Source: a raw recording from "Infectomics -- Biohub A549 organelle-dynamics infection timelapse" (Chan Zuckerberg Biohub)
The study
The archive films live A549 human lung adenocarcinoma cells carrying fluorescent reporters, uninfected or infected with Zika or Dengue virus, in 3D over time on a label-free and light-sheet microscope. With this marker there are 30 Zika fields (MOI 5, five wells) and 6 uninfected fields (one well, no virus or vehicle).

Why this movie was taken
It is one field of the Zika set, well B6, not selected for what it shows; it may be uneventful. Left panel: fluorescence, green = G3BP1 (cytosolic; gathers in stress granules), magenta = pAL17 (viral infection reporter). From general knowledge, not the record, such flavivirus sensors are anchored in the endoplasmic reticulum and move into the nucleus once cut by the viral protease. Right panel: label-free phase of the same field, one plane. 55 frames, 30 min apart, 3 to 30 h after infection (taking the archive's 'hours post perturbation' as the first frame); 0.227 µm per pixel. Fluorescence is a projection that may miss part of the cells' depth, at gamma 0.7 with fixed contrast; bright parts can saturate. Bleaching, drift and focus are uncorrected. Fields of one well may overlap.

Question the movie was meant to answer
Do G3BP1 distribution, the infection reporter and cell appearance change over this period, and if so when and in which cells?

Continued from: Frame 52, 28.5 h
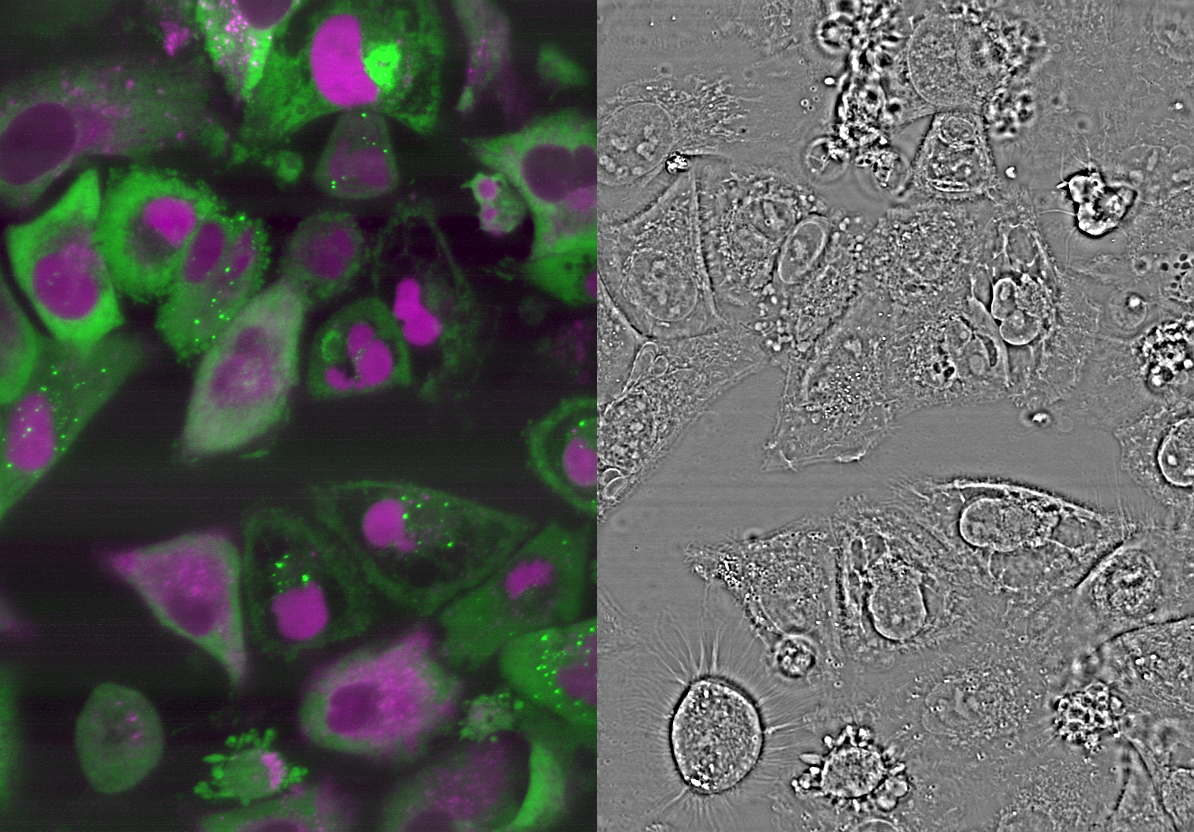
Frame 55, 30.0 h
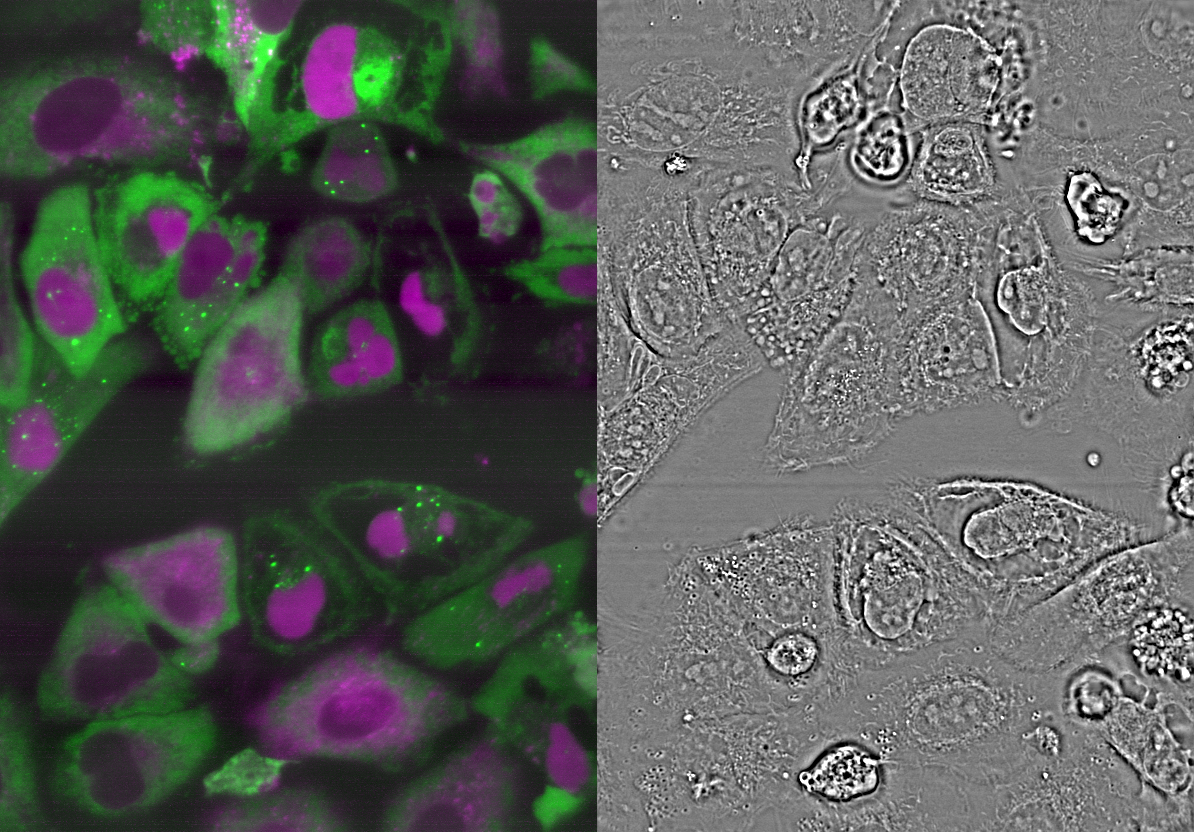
Division and death run side by side to the end of the movie. The large rounded cell divides by 29.0 h, confirming mitosis, and its daughters flatten by 29.5 h with nuclei poor in both markers. Nuclear reformation therefore did not by itself trap much reporter here, which modestly strengthens the cleavage reading elsewhere, although reporter abundance varies between cells.

At the right edge, a cell holding G3BP1 foci through 29.0 h is a dim, blebbed mass by 29.5 h. Above it, a cell with a reporter-filled nucleus collapses by 30.0 h. The dying cell near the bottom loses its blebs and shrinks, with its remaining reporter gathered at one end before fading.

The bright top cell opens large G3BP1-free cavities by 30.0 h while keeping its G3BP1 patch and nuclear reporter. In the left-hand cluster cell, smooth G3BP1 condenses into foci by 29.0 h, then partly clears, about 4 h after its nuclear reporter began to exceed the cytoplasm, repeating the order seen in the left-edge cell. Uninfected fields followed over the same 27 h keep reporter out of most nuclei, show no comparable vacuoles or G3BP1 rings and no rise in G3BP1 foci, which ties all three changes to virus exposure in general, though not each focus to infection, and one untreated well cannot exclude a well effect.

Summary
These A549 cells read viral protease activity through pAL17, which probably enters the nucleus once cut from the ER, and translational stress through G3BP1, which can condense into stress granules. At 3 h G3BP1 is smooth and most reporter lies outside nuclei. Nuclear reporter overtakes the cytoplasm in the tapering and broad cells at 7.5 h, in a bright cluster cell by 9.5 h, and in most neighbours by 13.5-17 h; the left-hand cluster cell follows only at about 25 h, and a few cells stay poor to 30 h. This asynchrony could reflect different times of viral entry, rates of replication or second-round infection.

G3BP1 foci without cleavage signal are clear only in the narrow cell, which condenses and clears twice (4.5-9.0 h and 20.0-20.5 h). Most other well-tracked cells form foci during or after reporter entry. Some instead gather G3BP1 in a ring-like patch beside a dented nucleus. Large vacuoles appear from 13.5 h, shrinking in some cells and preceding death in others. Deaths accumulate after about 19 h, mostly by blebbing and fragmentation, while reporter-poor cells still divide as late as 29 h.

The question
Yes, all three features change. About half of measurable nuclei hold at least 1.5 times more reporter than their cytoplasm by 15-22 h, against mostly a tenth or fewer, and at most a fifth, in two uninfected fields. G3BP1 foci appear in the narrow cell, then the central and upper-right cells (11.0-11.5 h) and others to 29 h; their number stays flat in uninfected fields. Vacuolation starts in the tapering cell at 13.5 h and reaches the broad cell at 18.0 h, which dies at 23.5-24.0 h. Uninfected fields show no comparable vacuoles, and another infected well shows nuclear reporter, foci and vacuoles. The changes therefore belong to virus exposure, with the limit that the controls are one well without vehicle. Foci and vacuoles vary in timing and need not end in death. Without viral antigen staining or a second granule marker, the movie cannot show that every focus is a stress granule.

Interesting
1. Reporter-positive nuclei curve around a G3BP1-rich, often ring-like patch (from 10.0 h in the upper-right daughter; later in the tapering and bright top cells). Zika builds a ring-shaped replication compartment beside the nucleus (PMC13517270), and G3BP1 collects with viral double-stranded RNA (PMC6613768), so the patch may mark it. Lobed nuclei alone also occur in uninfected cells; the G3BP1 ring does not in the fields compared. Staining for double-stranded RNA, NS3 and lamin would test it.

2. Large vacuoles can collapse while cells survive for hours: the upper-right cell refills with G3BP1 by 18.0 h but fragments at 23.5 h, and the tapering cell's cavities shrink by 22.5 h and it lives to 30 h. Vacuolation may be a reversible swelling rather than a commitment to death. I am fairly sure of the reversal, not of the membrane source. ER and endosome markers with a fluid-phase dye would identify it.

3. In several cells G3BP1 condenses only as, or hours after, reporter enters the nucleus (central cell 11.0 h, left-edge cell 16.5 h, left-hand cluster cell 29.0 h). Viral suppression of stress granules may be leaky or phase-dependent; foci in the uncleaved narrow cell show that other triggers exist. Co-imaging a second granule marker with phosphorylated eIF2α and viral RNA would test it.

